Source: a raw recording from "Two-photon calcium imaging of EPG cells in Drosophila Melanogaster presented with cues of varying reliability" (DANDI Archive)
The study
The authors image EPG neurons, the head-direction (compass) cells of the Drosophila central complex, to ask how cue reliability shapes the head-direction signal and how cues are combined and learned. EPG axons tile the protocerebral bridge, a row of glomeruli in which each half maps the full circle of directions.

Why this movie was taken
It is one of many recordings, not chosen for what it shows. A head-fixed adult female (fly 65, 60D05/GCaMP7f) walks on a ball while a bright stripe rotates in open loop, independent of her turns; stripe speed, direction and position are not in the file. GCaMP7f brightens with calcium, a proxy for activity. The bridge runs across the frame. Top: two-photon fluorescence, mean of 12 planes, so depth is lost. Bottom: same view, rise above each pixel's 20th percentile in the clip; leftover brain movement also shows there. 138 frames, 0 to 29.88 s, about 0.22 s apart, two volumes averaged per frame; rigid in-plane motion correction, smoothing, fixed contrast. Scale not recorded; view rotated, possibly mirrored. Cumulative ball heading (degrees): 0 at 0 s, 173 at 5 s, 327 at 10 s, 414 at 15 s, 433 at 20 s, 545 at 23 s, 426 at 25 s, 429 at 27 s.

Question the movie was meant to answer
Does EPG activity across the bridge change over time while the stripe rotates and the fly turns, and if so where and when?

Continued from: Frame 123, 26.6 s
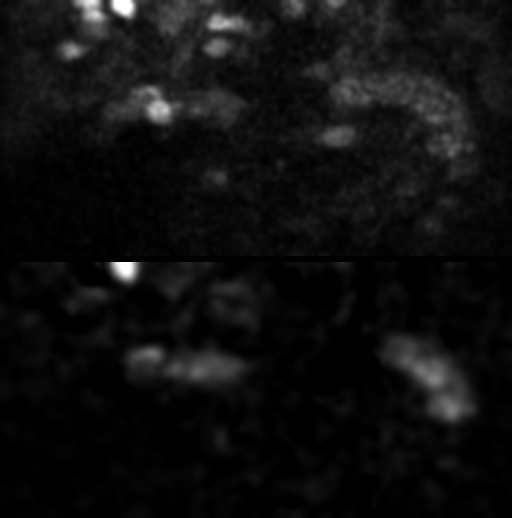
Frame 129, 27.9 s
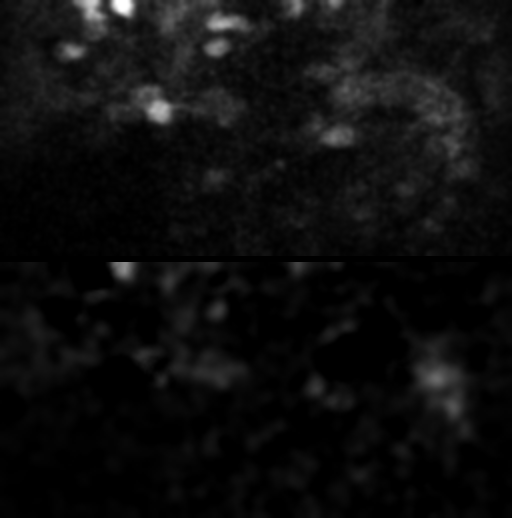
The compass bump weakens, first on its trailing side and then throughout, while its centre still creeps toward the end of the map. In the short-cluster half, EPG axons in the old lateral focus lose calcium from 27.0 s and are nearly silent by 27.7 s, while those toward the midline hold until about then and fade sharply by 27.9 s. In the arc half, the medial side falls silent and the bend dims steadily, so the lateral end is almost as strong as the bend by 27.9 s. A faint rise also appears in the patch at the opposite, medial end, which represents neighbouring directions. The remaining activity has therefore moved nearly another glomerulus since 26.6 s, and is probably starting to straddle the map's edge.

The trailing loss fits continued suppression of the cells behind. The overall drop may reflect weaker drive: in other work, EPG bump amplitude is higher when flies turn faster (PMC9729112), and net heading barely changed from 25 to 27 s. That cannot be the whole cause, since the bump was strong at 17.9 s with heading just as steady. Two off-bridge spots dim as well, but others keep their brightness, so a general depth change is not evident.

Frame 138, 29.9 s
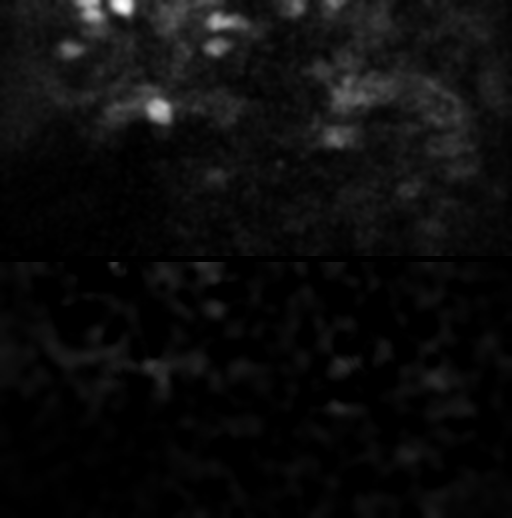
The compass bump lingers near the edge of its map, then nearly collapses in both halves together. EPG axons toward the midline in the short-cluster half regain a little calcium at 28.6 to 28.8 s, so the sharp drop at 27.9 s was partly temporary there. The arc half does not rally: the bend keeps fading while the lateral end only holds until about 28.8 s, with a faint rise still present in the medial patch, the neighbouring directions on the ring. All these foci then fade steeply by 29.2 s, a pace compatible with GCaMP7f decay, and are almost gone by 29.9 s.

At the very end the arc's medial end rises from below its baseline back to about baseline, and the cluster's lateral glomeruli recover faintly. A weakening bump probably imposes less inhibition, letting previously silenced cells resume low activity. A new focus could be starting there, but no peak has formed. Reduced drive from slower walking or less reliable cues might explain the collapse, but heading after 27 s is not given. Two bright off-bridge spots near the cluster are also dim, but others keep most of their brightness, so depth drift is an unlikely main cause.

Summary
EPG axons carry the ellipsoid body's compass bump to both halves of the protocerebral bridge, so one bump appears as two peaks. In other work, local excitation and broad inhibition sustain it, while turning and visual signals move it. Here the bump wandered over about five of the eight glomeruli in the arc half, roughly 240° of the compass, without steady rotation. It hovered near mid-arc for 5 s, with shifts of a glomerulus or less, and stepped medially at 5.2 to 5.9 s and again, by about two glomeruli, at 8.5 to 10 s, to the edge of the map. It returned from 11.3 s and, after a pause, advanced the opposite way at 15.0 to 17.7 s, about four glomeruli in all. It slipped back from 17.9 s, with a last medial excursion at 22.7 to 23.8 s. From 24.2 to 27 s it advanced again by nearly three glomeruli, crept toward the end of the map as it weakened, and nearly collapsed by 29.9 s. Inhibition probably shaped the handovers, but it was not imaged.

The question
Yes, EPG activity changes in place and strength. The best evidence is paired: both halves shift together at 15.5 to 17.2 s, back by 19.0 s, and forward at 24.2 to 26.6 s, and both fade by 29.2 to 29.9 s. At 5.9 and 9.2 to 12 s the step is seen in one half only, because the other half's lateral glomeruli are almost dark. Static tissue shows no matching focus jump after the first frame. Second by second, the bump moved medially in the arc half when heading increased and the other way when it fell or paused (correlation about -0.7), which supports turning signals as one driver. This is a single clip, and the stripe's position is unknown.

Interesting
1. Heading accumulated 545° by 23 s, yet the bump ended close to where it began. A turning signal of gain about 0.7 to 1.1, plus a steady opposing drift of about 14 to 22° per second, accounts for some three quarters of its position. An open-loop bar in other work turned at about 18° per second (PMC9729112), so the stripe may supply the drift. Moderate confidence: another recording of this fly gives the same sign for turning but does not confirm the drift. Regress on logged stripe position, and compare with darkness.

2. The bump sometimes broadened ahead before its trailing side fell silent (24.6 to 25.5 s), and once broadened then slipped back (17.9 to 19.0 s) as turning resumed. Excitation may recruit cells before inhibition settles the contest. Moderate confidence, since GCaMP7f decay and frame averaging blur timing. Image the ellipsoid body faster, with a voltage indicator, and weaken bridge inhibitory interneurons.

3. Both peaks nearly vanished by 29.9 s, as the arc's previously quiet medial end returned to baseline. Lower drive may release inhibition. The fade is clear and several off-bridge spots kept most of their brightness, but its cause is unknown. Compare with walking speed and stripe brightness, using a calcium-insensitive marker to exclude depth drift.

